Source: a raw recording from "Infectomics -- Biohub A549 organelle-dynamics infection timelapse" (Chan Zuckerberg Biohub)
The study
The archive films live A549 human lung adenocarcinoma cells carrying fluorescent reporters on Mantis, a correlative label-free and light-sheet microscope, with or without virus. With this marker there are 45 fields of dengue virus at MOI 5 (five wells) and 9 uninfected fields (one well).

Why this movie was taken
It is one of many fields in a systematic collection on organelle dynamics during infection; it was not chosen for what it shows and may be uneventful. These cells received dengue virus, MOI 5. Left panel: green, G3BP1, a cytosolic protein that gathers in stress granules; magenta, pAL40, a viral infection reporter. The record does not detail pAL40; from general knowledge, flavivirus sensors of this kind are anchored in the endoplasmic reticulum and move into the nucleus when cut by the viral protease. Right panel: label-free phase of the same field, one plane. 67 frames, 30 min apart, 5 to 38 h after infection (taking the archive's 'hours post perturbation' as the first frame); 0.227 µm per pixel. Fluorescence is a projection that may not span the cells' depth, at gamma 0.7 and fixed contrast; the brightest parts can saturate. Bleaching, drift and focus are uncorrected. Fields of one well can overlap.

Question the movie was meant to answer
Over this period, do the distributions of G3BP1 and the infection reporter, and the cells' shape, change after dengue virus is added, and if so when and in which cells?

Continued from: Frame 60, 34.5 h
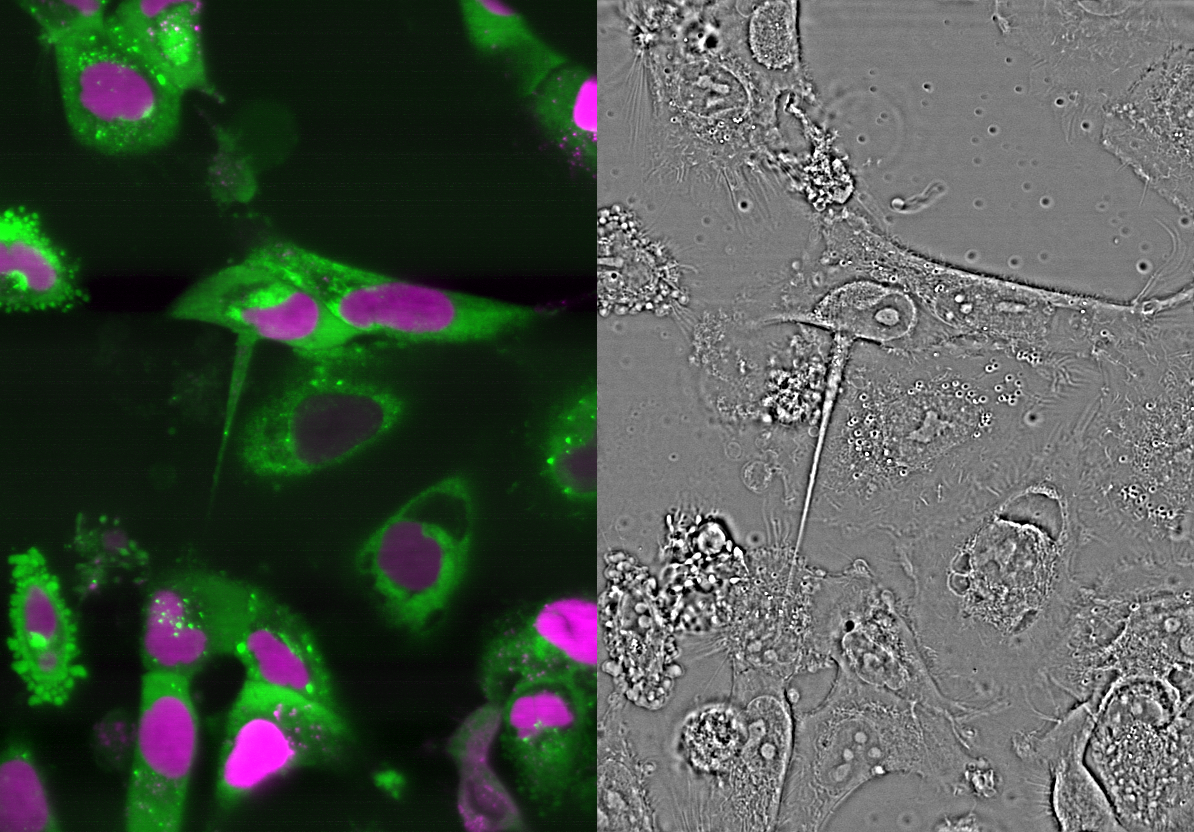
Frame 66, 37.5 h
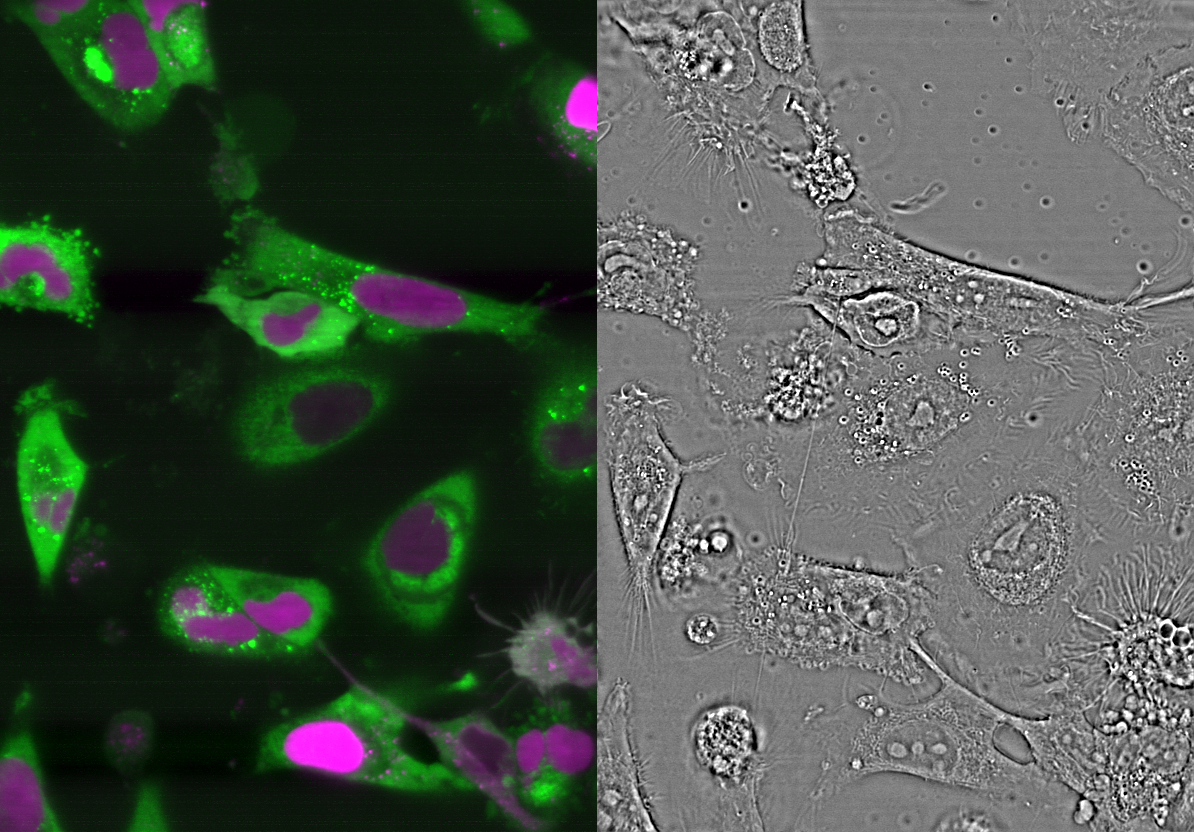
The spindle-shaped lower-left cell recovers, so its prolonged blebbing was not terminal. It loses most blebs by 36.5 h, blebs mainly at one end at 37.0 h, then spreads again by 37.5 h. Its compact G3BP1 body fades as smaller foci appear, compatible with a remodelling condensate, although flattening could also expose foci. Its collapsed neighbour becomes a smooth sphere holding dilute G3BP1 and a compact pAL40 body at 35.0 h, then loses both by 35.5 h, so its last sealed membrane has failed.

The pAL40-rich cell has also respread, its nucleus distinct and still darker than the cytoplasm, so it shows no convincing cleavage even this late. At the lower right edge, a cell with strong nuclear pAL40 contracts onto retraction fibres by 37.0 h and its reporters mix; death and mitosis both remain possible.

Stress granules still vary by cell. They coalesce beside the top cell's nucleus and crowd into the nuclear fold of the left cell in the lower touching pair, while its partner, the small bright expresser, loses its second set by 35.5 h. The central dim-nucleus cell regains one large G3BP1 body at 35.0 h, which shrinks until the cytosol is clear by 37.0 h; translation has probably restarted. The long upper central cell abruptly fills with foci at 37.5 h. The central-right cell's large vacuole collapses by 36.0 h.

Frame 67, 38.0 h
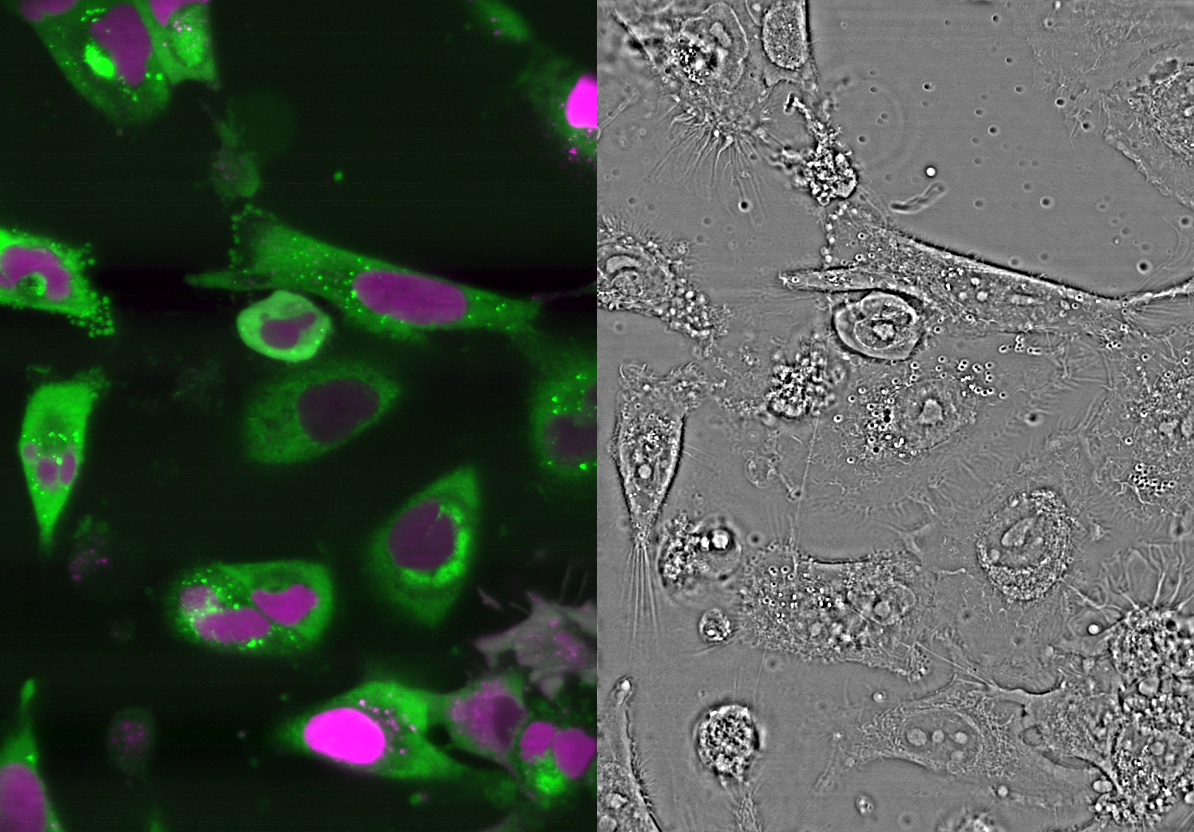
The system ends mixed, with cells still changing shape while stress granules stay specific to individual cells. The bright cell tucked under the long central cell has withdrawn its corners and rounded up, but pAL40 still fills an indented nucleus, so neither mitosis nor death can be called. The long central cell itself keeps the many G3BP1 foci it has just formed. The pAL40-rich cell has pulled in its long process and contracted, yet its nucleus is still darker than the surrounding cytoplasm, so there is no sign of reporter release in it at the end.

At the lower right edge, the collapsed cell is an angular, dim mass with mixed reporters. The absence of a plate or daughters leans toward death over mitosis.

The spindle cell stays spread, confirming recovery. Its pAL40-filled nucleus shows about three bodies, either lobes or separate micronuclei; it is probably the middle daughter of the earlier strong-expresser divisions, which already had separate nuclear bodies soon after mitosis. Its G3BP1 is in small foci.

In the lower touching pair, foci lie only in the left cell. Its partner, with similarly strong nuclear pAL40, stays diffuse, again showing that reporter release does not predict granules.

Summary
Dengue translates its genome on the ER, where its protease should cut pAL40 and send a fragment to the nucleus. Viral RNA can also activate PKR, stalling translation and condensing G3BP1 into stress granules. At 5 h both responses were absent: pAL40 outlined dark nuclei and lay in cytoplasmic puncta. Nuclear pAL40 rose from 8 to 9 h in the first cells, up to about 3 h later in others, and was present in most by 12.5 h, probably reporting protease activity. Granules appeared at 12 h in one cell, then formed and dissolved out of step in others. Some lasted hours, one cell made them twice, and none followed nuclear pAL40 simply.

Infection did not block division: three cells divided between 17.5 and 21 h, and pAL40 re-entered the daughter nuclei. From about 20 h cells began to collapse, with soluble reporters lost by 23 to 23.5 h in the first two and further deaths later. Blebbing alone did not predict death, since the spindle cell recovered by 37.5 h. At 38 h living, granule-bearing and dead cells coexisted.

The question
Largely answered. Both distributions and cell shape change. pAL40 moves into nuclei from 8 to 9 h in one upper strong expresser and a few others, by 12.5 h in most cells (compare 5 and 15 h). G3BP1 forms foci from 12 h in individual cells (15, 22.5, 28 and 38 h). Blebbing was already present in one cell at 5 h; sustained collapse begins around 20 to 22.5 h. A pAL40-rich cell kept a dark nucleus through 38 h. In three uninfected fields, nuclei stayed dark, late G3BP1 stayed mostly diffuse and cells filled in the space, while two other infected wells also filled their nuclei with pAL40 and formed foci. This supports a dengue-dependent cause for both reporter changes. Blebbing cells and lobed nuclei also occur without virus, so those cannot be blamed on it. The controls come from one well and may overlap; without viral staining, infection of each cell is inferred, and cells entering, leaving and overlapping limit tracking.

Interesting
1. The central cell that kept granules from about 15 to 36 h had a dim nucleus: its pAL40 rose until 15 h, then fell almost to its starting level by 28 h, while others stayed bright. Its stalled translation may limit synthesis of viral protease or reporter. Low confidence: dilution, bleaching and expression level also fit. PKR-knockout cells, puromycin labelling and NS3 staining would test this.

2. Daughters of the strong expressers had lobed or separate nuclear bodies at 19 to 22.5 h. One nucleus became nearly oval; another daughter, probably the later spindle cell, survived about 20 h and ended with about three bodies. Infection or reporter overload may disturb chromosome segregation or envelope reassembly, but lobed and multiple nuclei are also common in uninfected fields, so the cell line itself may explain them. Histone and lamin imaging in infected and uninfected dividing cells would test it.

3. Large vacuoles excluding the reporters opened in one cell at 27.5 h and in two more by 28.5 h, and resolved by 28.5, 33 and 36 h, without immediate death. They could be swollen ER or endosomes. Reversibility is fairly certain, identity unknown. Live ER and endosome markers, with dextran uptake, would distinguish them.

